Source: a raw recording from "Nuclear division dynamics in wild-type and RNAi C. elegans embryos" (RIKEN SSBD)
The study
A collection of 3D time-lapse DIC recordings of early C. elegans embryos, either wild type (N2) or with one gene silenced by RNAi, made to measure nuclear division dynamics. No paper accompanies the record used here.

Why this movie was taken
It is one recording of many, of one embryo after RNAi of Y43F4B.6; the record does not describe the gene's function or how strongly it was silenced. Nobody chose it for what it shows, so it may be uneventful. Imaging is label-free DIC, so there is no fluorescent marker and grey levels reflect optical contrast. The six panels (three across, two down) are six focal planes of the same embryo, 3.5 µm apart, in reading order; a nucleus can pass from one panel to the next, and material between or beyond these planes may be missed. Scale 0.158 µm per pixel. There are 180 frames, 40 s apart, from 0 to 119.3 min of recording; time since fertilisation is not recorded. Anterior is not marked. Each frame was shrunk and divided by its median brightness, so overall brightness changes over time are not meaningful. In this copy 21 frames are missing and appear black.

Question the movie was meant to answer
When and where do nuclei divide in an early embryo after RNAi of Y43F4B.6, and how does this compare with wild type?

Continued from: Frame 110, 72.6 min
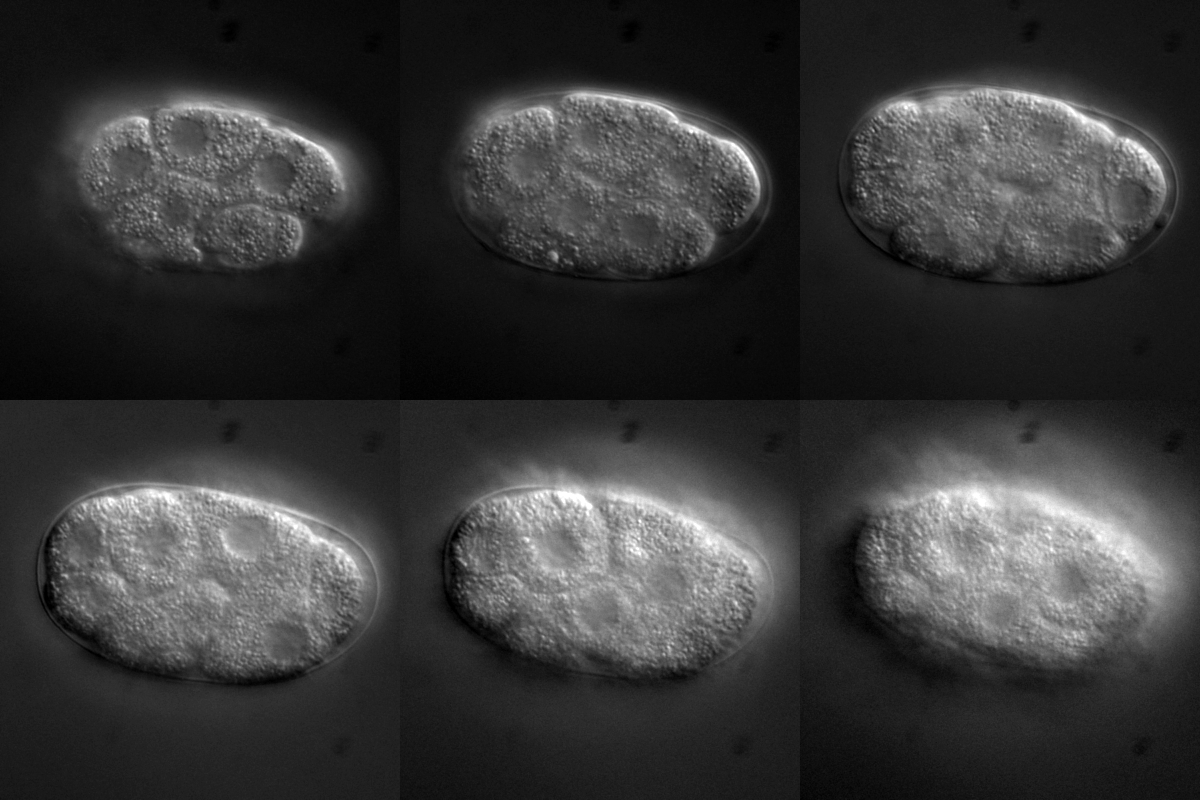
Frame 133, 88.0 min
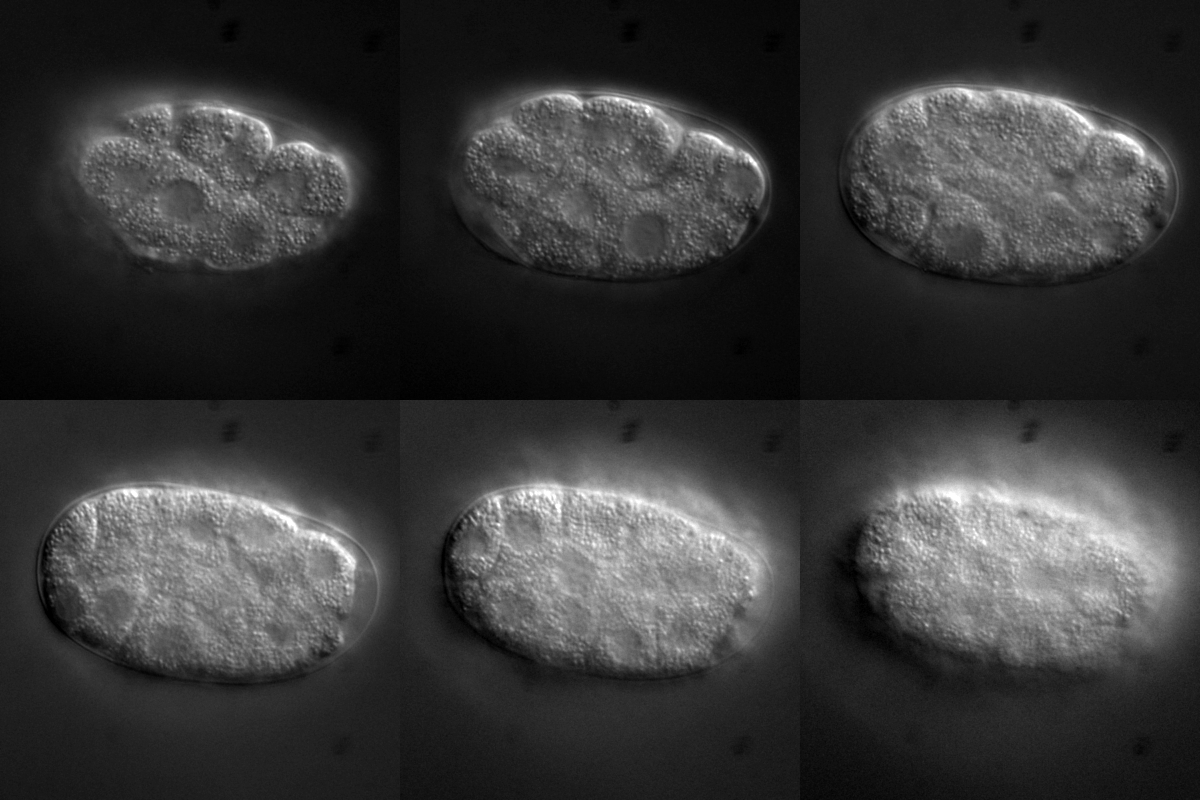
The embryo has completed another AB round, about 20 min after the last, and C and P3 have divided too, giving about 24 cells. AB nuclei enlarge and sharpen until about 80 min. By 82.6 several anterior ones have blurred, fitting envelope breakdown, and by 85.3 the dorsal cortex is scalloped into smaller lobes. At 88.0 clefts separate these lobes and only small, faint nuclei are visible, so the daughters are probably reassembling envelopes. Some AB divisions are too deep to confirm.

C divided first: its large dorsal nucleus loses definition by 75.3 min, and a smaller one has re-formed there by about 80, though no furrow is seen. P3 then rounds up at the posterior pole, its clear zone softening from about 79. By 83.3 a boundary splits it into an upper cell, probably D, and a smaller one against Ep, probably P4. Both have nuclei soon after. In wild type the germline daughter likewise stays beside the E lineage.

Two MS daughters and Ea and Ep keep interphase nuclei at 88.0, as expected of their slower cycles. In wild type Ea and Ep start inward at the 26-cell stage (PMC3583717). This embryo has probably not quite reached it, and no ingression is evident.

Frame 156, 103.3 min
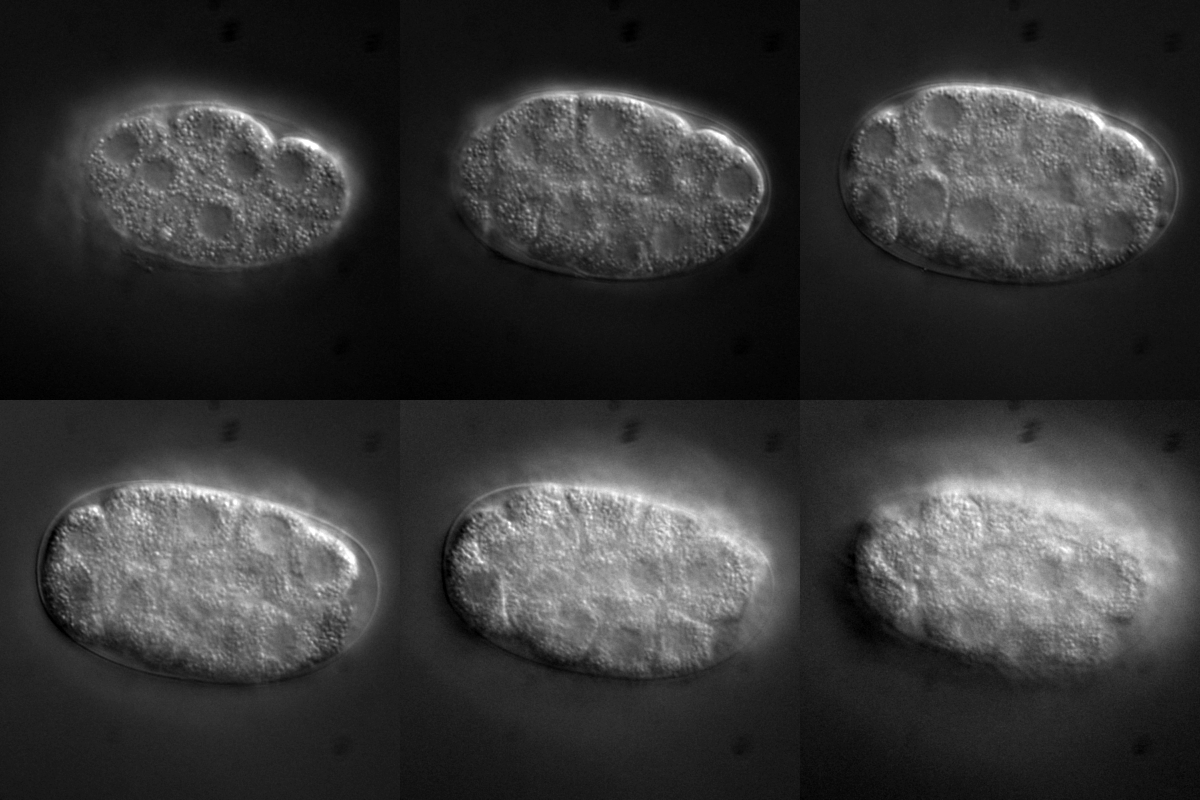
The AB descendants have spent this interval in interphase, while slower lineages divide around them. Their small, faint nuclei enlarge from about 93 min, and by 103.3 many near the upper surface are large, crisp and evenly spaced, fitting nuclear growth before the next round. Most are still intact about 15 min after division.

The two MS daughters divide together: one large ventral nucleus softens by 90.6 min and is gone by 91.3, its neighbour fades in the same minutes, and new boundaries lie there by 93.3. That should bring the embryo to the 26-cell stage, when gastrulation starts in wild type. The two E daughters, by contrast, keep large nuclei throughout, as expected of their lengthened cycle. The more ventral one, probably Ea, shifts about 4 µm inward from the ventral surface. The ventral cortex below starts to lose its contact with the shell only after about 102 min, so this is probably the beginning of ingression.

Posteriorly, the small, sharply bounded cell prominent near 93 min is probably P4. A deep dorsal-posterior cell rounds up from 96 to 100.6 min, then loses its clear zone; it is probably a C daughter entering mitosis. The order still resembles wild type.

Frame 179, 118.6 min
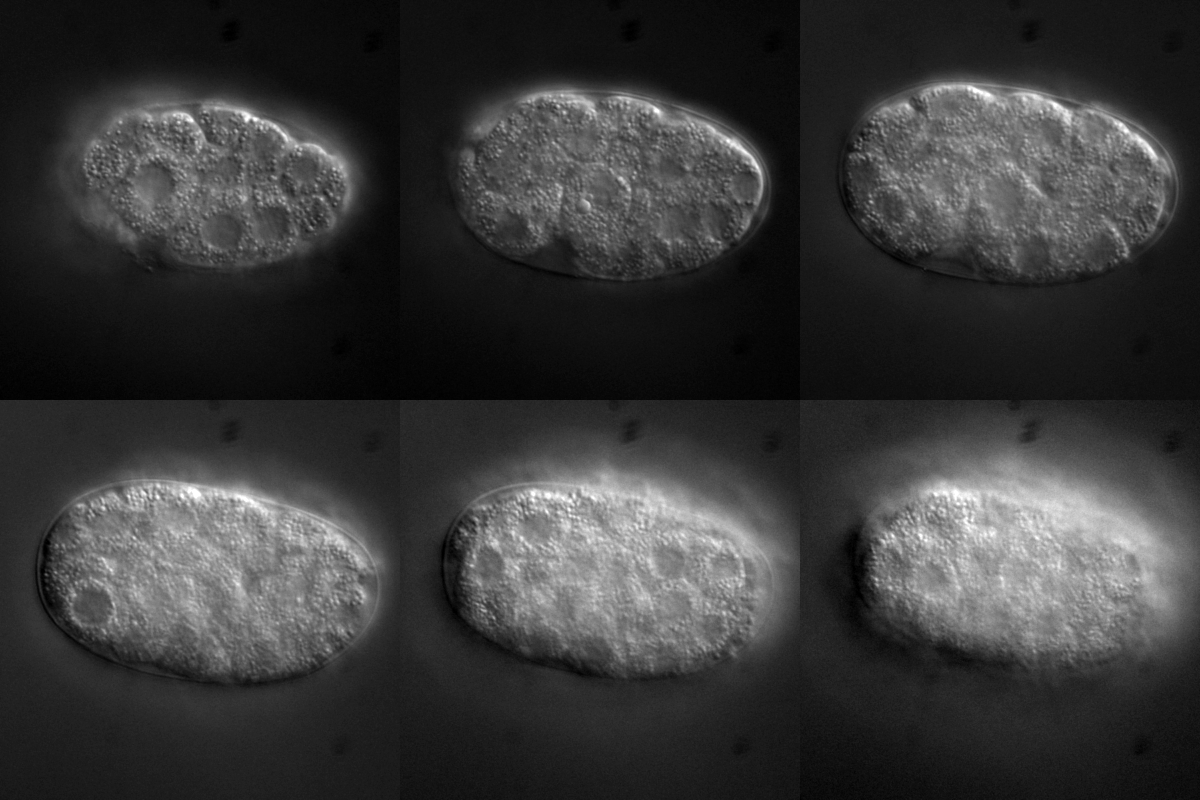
The embryo is internalising its gut precursors while the AB lineage divides again. From about 105 min the ventral surface beneath the two E daughters pulls away from the shell, and by 109 it forms a pocket about 3 µm deep, flanked by P4's region behind and probable MS descendants in front. Ea's nucleus moves 3-4 µm further inward and about 4 µm anteriorly, and Ep's shifts anteriorly with it, staying behind and deeper. In wild type, Ea and Ep constrict their apical surfaces with myosin and neighbours close over them (PMC10081768). The pocket appears before these neighbours round up, so their rounding alone is a poor explanation. By 118 a neighbour bulges into it from behind, narrowing it to a cleft, but closure is not seen. Ep's nucleus shrinks and blurs from about 116.7, and Ea's softens by 118.6; both may be approaching division, though a change of depth could contribute.

Many anterior and dorsal AB nuclei fade by about 108-109 min. By 114-116 the dorsal cortex is again cut into small lobes, and by 118.6 paired small nuclei appear deep in the anterior, probably new daughters. This round comes about 26 min after the last. Posteriorly, a sharp ventral nucleus remains in interphase, possibly in P4 or D. The order still resembles wild type.

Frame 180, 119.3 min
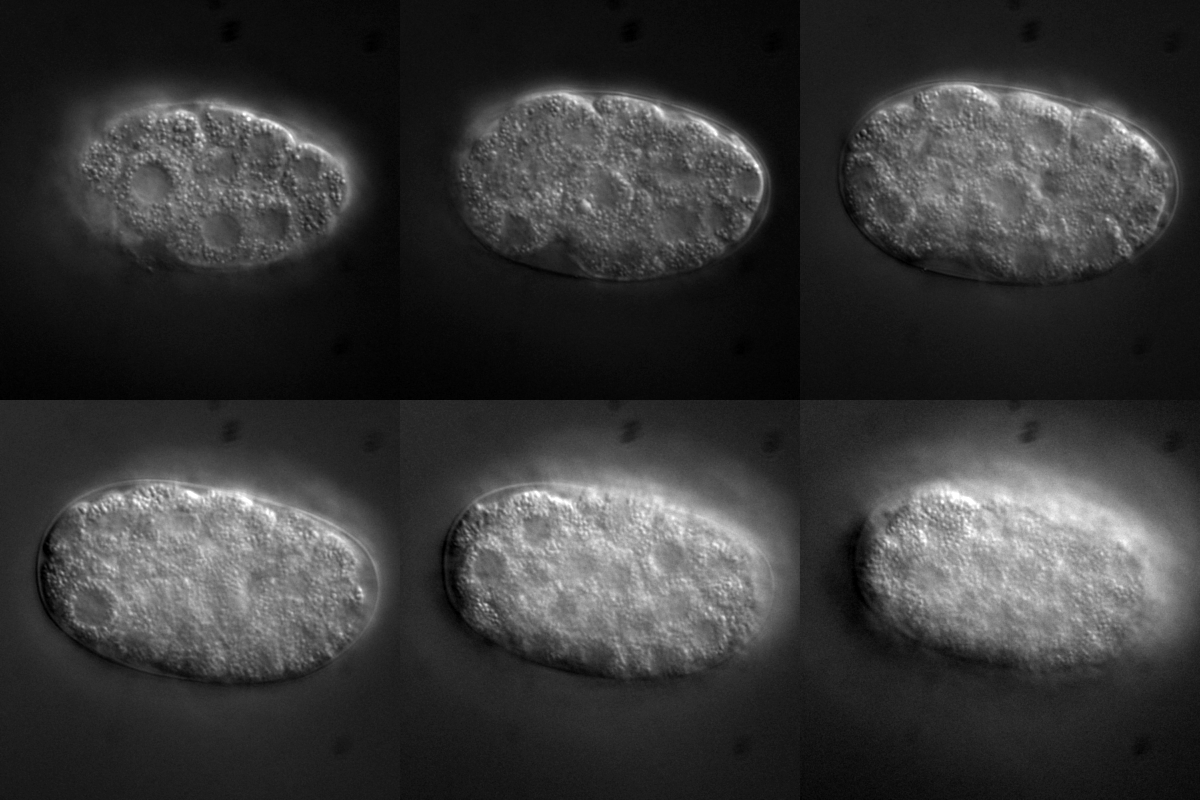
The embryo continues its AB division round and gut internalisation, with little net change in these last 40 s. The ventral cleft below and behind Ea persists without closing over. Ea's nucleus stays deep, softly outlined and still recognisable, and Ep's remains small and faint, so neither completed ingression nor division is shown. In wild type, both E cells are fully covered before they divide (PMC10081768); the recording stops too early to test that here. Near the dorsal cortex, between the small lobes, one or two smooth patches are slightly clearer, fitting AB daughters rebuilding their envelopes and importing protein.

The sharp posterior-ventral nucleus, possibly in P4 or D, becomes paler and less crisp. It could be approaching envelope breakdown, but nuclei one plane deeper sharpen simultaneously, so a small shift in depth is equally plausible.

The recording ends with AB divisions leading, slower MS, E and posterior lineages, and no clear departure from wild type in order or position. This cannot show whether Y43F4B.6 is dispensable here, because silencing strength is unknown.

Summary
The zygote polarises its cortex, cleaves unequally, and passes its daughters different fates and cell-cycle clocks. Cortical contractions gathered into a pseudocleavage furrow by 6.7 min. The maternal pronucleus then crossed the furrow at about 11 µm/min and met the paternal one by 8.0 min, probably hauled by dynein. The pair centred and turned, and by 19.3 min cleavage had produced a larger AB and a smaller P1.

AB entered mitosis near 28 min, 1-3 min before P1. AB's division skewed in the eggshell and laid out dorsal and ventral, giving ABa, ABp, EMS and P2 by 35.3 min. Around 47-51 min ABa and ABp divided along left-right, and their deep daughters shifted anteriorly by about 6 µm. EMS followed, then P2, giving about eight cells by 58 min.

Further AB rounds began near 62, 82 and 108 min, while MS, E, C and P3 cycled more slowly. Both E daughters stayed in interphase as the ventral surface beneath them sank from about 105 min. Gastrulation thus began, but was not seen to finish.

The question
The movie answers this in large part. Divisions are timed and placed: P0 along the long axis (12.7-19.3 min), AB transversely then skewed (28.0-32.7), P1 along the long axis (30.7-35.3), ABa and ABp left-right (44.7-51.3), EMS anterior-posterior (46.7-51.3), P2 unequally (50-54.7), ABal (furrow 64.0), MS (69-70), E (70-72), C (about 75-80) and P3 into probable D and P4 (83). Later AB and C-lineage divisions are mostly inferred from fading nuclei and new lobes.

Order, axes and size asymmetries resemble N2 recordings of the same collection, and an anterior eggshell gap appears in N2 as well. Timing is slightly slower: from AB's cleavage to that of ABa and ABp took about 17 min, against 13-14 in three N2 embryos, while P0 to AB was similar (about 14). A second Y43F4B.6 embryo was slower still, about 18 and 21 min. Temperature and silencing strength are unknown, so this is no proof of a gene effect.

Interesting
1. The E pair kept interphase nuclei from about 73 to at least 116 min while moving inward. In wild type these cells gain a G2 phase (PMC9641140), and dividing before being covered marks failed internalisation (PMC10081768). Here Ep's nucleus blurred from 116.7 with the pocket still open. Whether cover or division came first is unknown; a longer recording with a membrane marker would settle it.

2. Chirality appears normal. With anterior and dorsal assigned, the deep side is left if the first panel is nearest the viewer and the image is not mirrored. In an N2 embryo lying the opposite way up, the shallow ABp daughter is the anterior one, which is the same handedness. I am fairly confident; confirming stack orientation would make it certain.

3. AB cycles lengthen, with mitotic entries roughly 17, 18, 20 and 26 min apart. Smaller cells may titrate replication or mitotic factors. The trend is fairly secure, though the last round rests on fading nuclei. Temperature-controlled N2 and RNAi embryos with histone and PCNA reporters would separate slowing by RNAi from normal lengthening.

